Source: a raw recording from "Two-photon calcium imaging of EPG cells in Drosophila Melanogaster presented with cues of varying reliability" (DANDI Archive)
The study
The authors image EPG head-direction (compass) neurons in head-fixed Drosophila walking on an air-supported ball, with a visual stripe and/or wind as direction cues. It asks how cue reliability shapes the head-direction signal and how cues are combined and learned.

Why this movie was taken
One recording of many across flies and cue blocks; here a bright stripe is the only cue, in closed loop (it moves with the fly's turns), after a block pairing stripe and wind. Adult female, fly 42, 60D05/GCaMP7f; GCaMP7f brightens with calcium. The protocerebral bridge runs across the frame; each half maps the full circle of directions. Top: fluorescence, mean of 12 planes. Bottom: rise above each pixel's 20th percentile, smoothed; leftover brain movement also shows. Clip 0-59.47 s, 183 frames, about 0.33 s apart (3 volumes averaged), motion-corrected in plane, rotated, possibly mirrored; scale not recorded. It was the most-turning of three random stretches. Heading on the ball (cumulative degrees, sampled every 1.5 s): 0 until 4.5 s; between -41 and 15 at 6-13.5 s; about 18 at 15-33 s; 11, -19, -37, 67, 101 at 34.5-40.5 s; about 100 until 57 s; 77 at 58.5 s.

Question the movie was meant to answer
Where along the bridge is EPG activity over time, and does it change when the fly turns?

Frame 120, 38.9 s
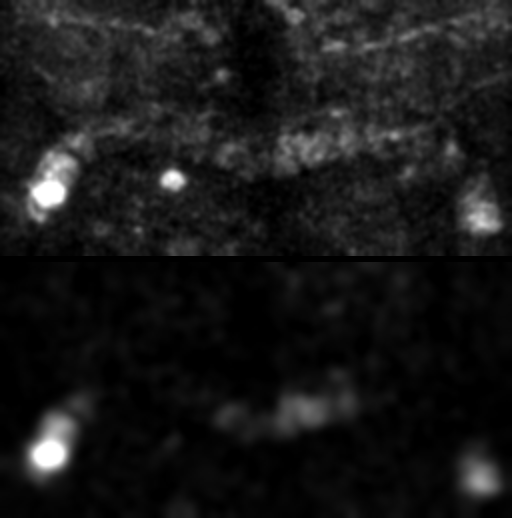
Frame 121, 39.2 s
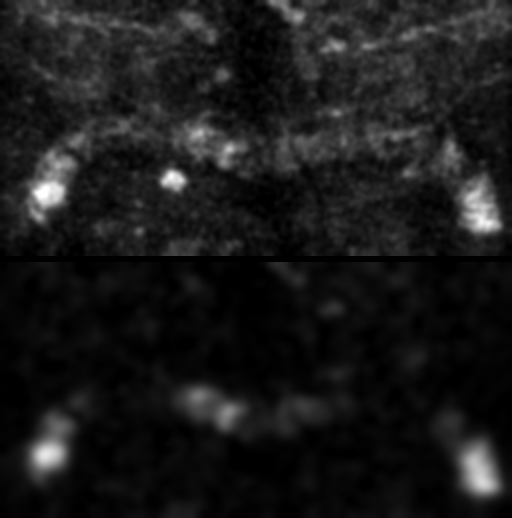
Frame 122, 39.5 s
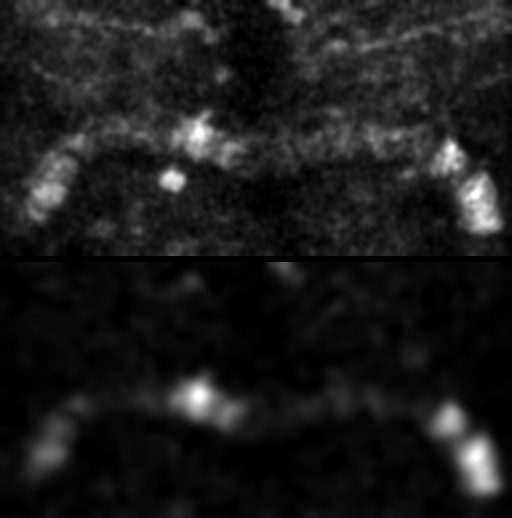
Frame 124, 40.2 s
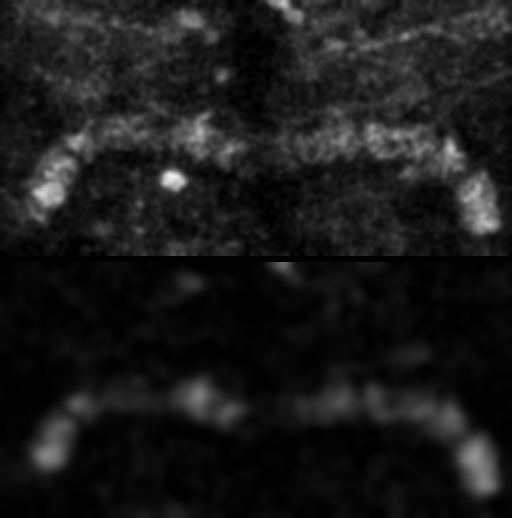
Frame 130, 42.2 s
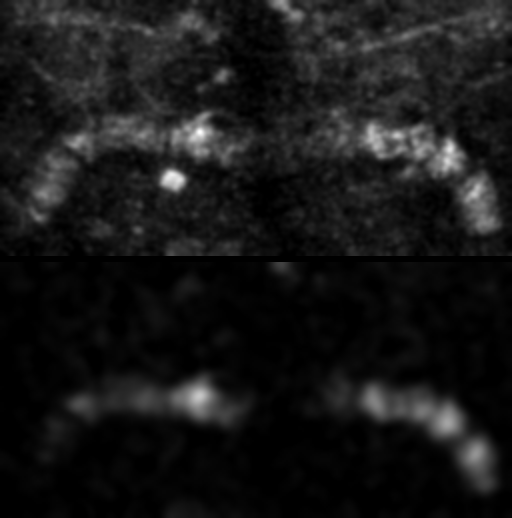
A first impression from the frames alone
Compass activity loses its single bump for 1-2 s after a large turn, and the old group rebrightens before the new group wins. Seen: at 39.5 s one new group is strong and the pre-turn group is fading. By 40.2 s peaks are lower and nearly every glomerulus carries some calcium, with the pre-turn outer group brighter again. It stays visible at 40.5 s and is almost gone by 42.2-42.5 s, with matched changes in the other half. Established: a ring attractor with broad inhibition should normally keep one compact bump, and indicator decay alone cannot make a fading group rise. Inference: two candidate headings may have competed briefly, for example a self-motion estimate against stripe input, or offsets left from the earlier stripe-wind pairing. Inhibition may also have been outrun. Recorded heading was nearly settled (67 at 39 s, 101 at 40.5 s, about 100 after), so continued turning does not obviously explain the 2 s resolution. A fast back-and-forth turn between samples remains the main alternative.

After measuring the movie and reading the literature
Fly compass briefly blurs after one turn
After one fast turn, a fly's brain compass stopped pointing clearly in one direction for about half a second while its old direction briefly lit up again; we cannot tell whether two directions competed, and most large turns we could check showed no such lasting blur.

The deciding tests, full-rate ball heading, stripe position and unaveraged volumes at 38-43 s, could not be run, so the cause is untested.

EPG neurons normally hold one bump of activity whose place on the bridge follows heading, repeated in each half. Here the bump sits on the first two or three octants until 38 s, then the fly makes its largest net turn (sampled heading -37 to 101 deg) and by 39.5 s the new place is strong. In the next frame all six old glomeruli brighten (mean 0.76 to 1.15 dF/F) while the new group drops by a third; decay alone would leave the old group dimmer. Vector strength falls to 0.09 against a median of 0.57, and a one-bump fit fails in frames 124-125. Registration and a control spot are steady, and total activity rises. This much is seen, once.

What it means is open. Intermediate glomeruli fill within about a second, and a mixture of pre- and post-turn profiles fits badly, which favours a brief swing back followed by one broad bump. Against that, a small second peak at L3 and its partner R4 persists in all of frames 122-131, as two headings would give. A two-position fit cannot decide, because it also wins later, when there is one bump. Fitted width (about 150 deg, later 133, against 80-93 before) is inflated by scaling each glomerulus to its own maximum; the left half is only slightly wider in plain dF/F.

Processing matters. Averaging three volumes could turn a fast swing into one frame with two lit places, so frame 123 alone could be an ordinary turn; earlier the bump jumps 60-100 deg and returns between heading samples. It explains the following seconds less well, since sampled heading stays at 99-101. Averaging 12 planes hides depth motion. The clip was chosen as the most-turning of three stretches, so it says nothing about frequency.

Repeats are mixed. Fly 38 twice holds five or six lit glomeruli for 2-3 s, after steps of only about 41-43 deg; its largest step accompanies a return to a compact bump. Fly 39 has spread frames at steady sampled heading, and fly 41, turning over 1,600 deg, shows only single flat frames. Of 22 heading steps of at least 50 deg, one began a flat state of two or more frames. A large turn is therefore not sufficient, and rebrightening was screened nowhere else.

The source paper drops poorly fitted points and relates wide bumps to weak inhibition; the passages read do not describe this sequence. Earlier fly work finds mean width independent of turning speed; mouse work finds a gain drop, opposite to the rise here.

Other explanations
A. Ordinary compact bump following a fast back-and-forth turn, smeared by 3-volume averaging and indicator decay. About 20% for the whole event, more likely for frame 123 alone. For: at 9.5 and 10.8-11.4 s the bump makes excursions of about 60-100 deg and returns, barely seen in the 1.5 s heading samples. Against: about 180 deg out and 90-180 deg back within about 0.7 s would be needed, and breadth lasts seconds at steady sampled heading.
B. Two competing headings (first reader; self-motion against stripe, or old against new offset). About 30%. For: frame 123 is better fitted by two positions 104-150 deg apart (unexplained 0.09-0.32 against 0.43-0.69 for one); matched second peak at L3/R4 for 10 of 10 frames; the final bump lies about 45-95 deg off the earlier bump-heading relation and drifts partly back. Against: pre + post template mixture fits badly (R2 -0.72 to 0.55, frames 123-129); L3/R4 is the edge of the old group, not its centre; two positions also fit better in frames 140-160, when one bump is seen, so that test cannot show competition. The competing inputs themselves are untested.
C. Movement or focus change. About 3%: matched opposite changes in both halves, steady control spot; out-of-plane motion was not measured directly.
D. Slow indicator tail only. About 2%: cannot make frame 123 rise; may contribute to the 1-2 s fade.

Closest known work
Nearest opened: PMC12321575 (source, passages): same preparation; poorly fitted moments and wide bumps exist, width tied to weak inhibition. Left as new: one described sequence of flattening with old-group rebrightening after a self-generated turn.
PMC5440168 (Turner-Evans 2017; opened, passages): EPG bump amplitude varies with turning speed, mean half-width is flat across speed bins (bridge bins reach 120-150 deg/s). Averages, no post-turn time course.
PMC10060160 (mouse reorientation; opened, passages): cue shift causes a transient drop in network gain. Differs: mouse, experimenter-shifted cue, activity drops; here total rises.
PMC9729112 (opened, passages): dopamine neurons scale with rotational speed, bump amplitude higher with speed; no flattening in the passages read.
PMC9584540 (search abstract only): multi-bump attractor theory.
PMC4704792, PMC7115876, PMC7753972: tried from memory, not available, not checked.

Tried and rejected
- Motion or focus artefact: unlikely. Indicator decay alone: rejected for frame 123.
- Two-position fit as proof of competition: rejected, it also wins in later one-bump frames.
- My own claim that there is no lasting gap between peaks: withdrawn; L3 exceeds L4 and R4 exceeds R5 through frames 122-131.
- A general link to large turns: rejected on the count, 1 of 22 steps of at least 50 deg.
- Arc-length vector strength across movies: noisy, and 0.16 throughout in the no-turn, near-noise movie.
- Fly 38 as two separate bumps: not settled. Lit glomeruli are neighbours on the ring, but L8 and R8 dip in frames 35-40; these are end regions that do not pair across halves, so an edge effect is possible.
- Fly 30 frames 102-103: a passing handover, compact again by about frame 106.

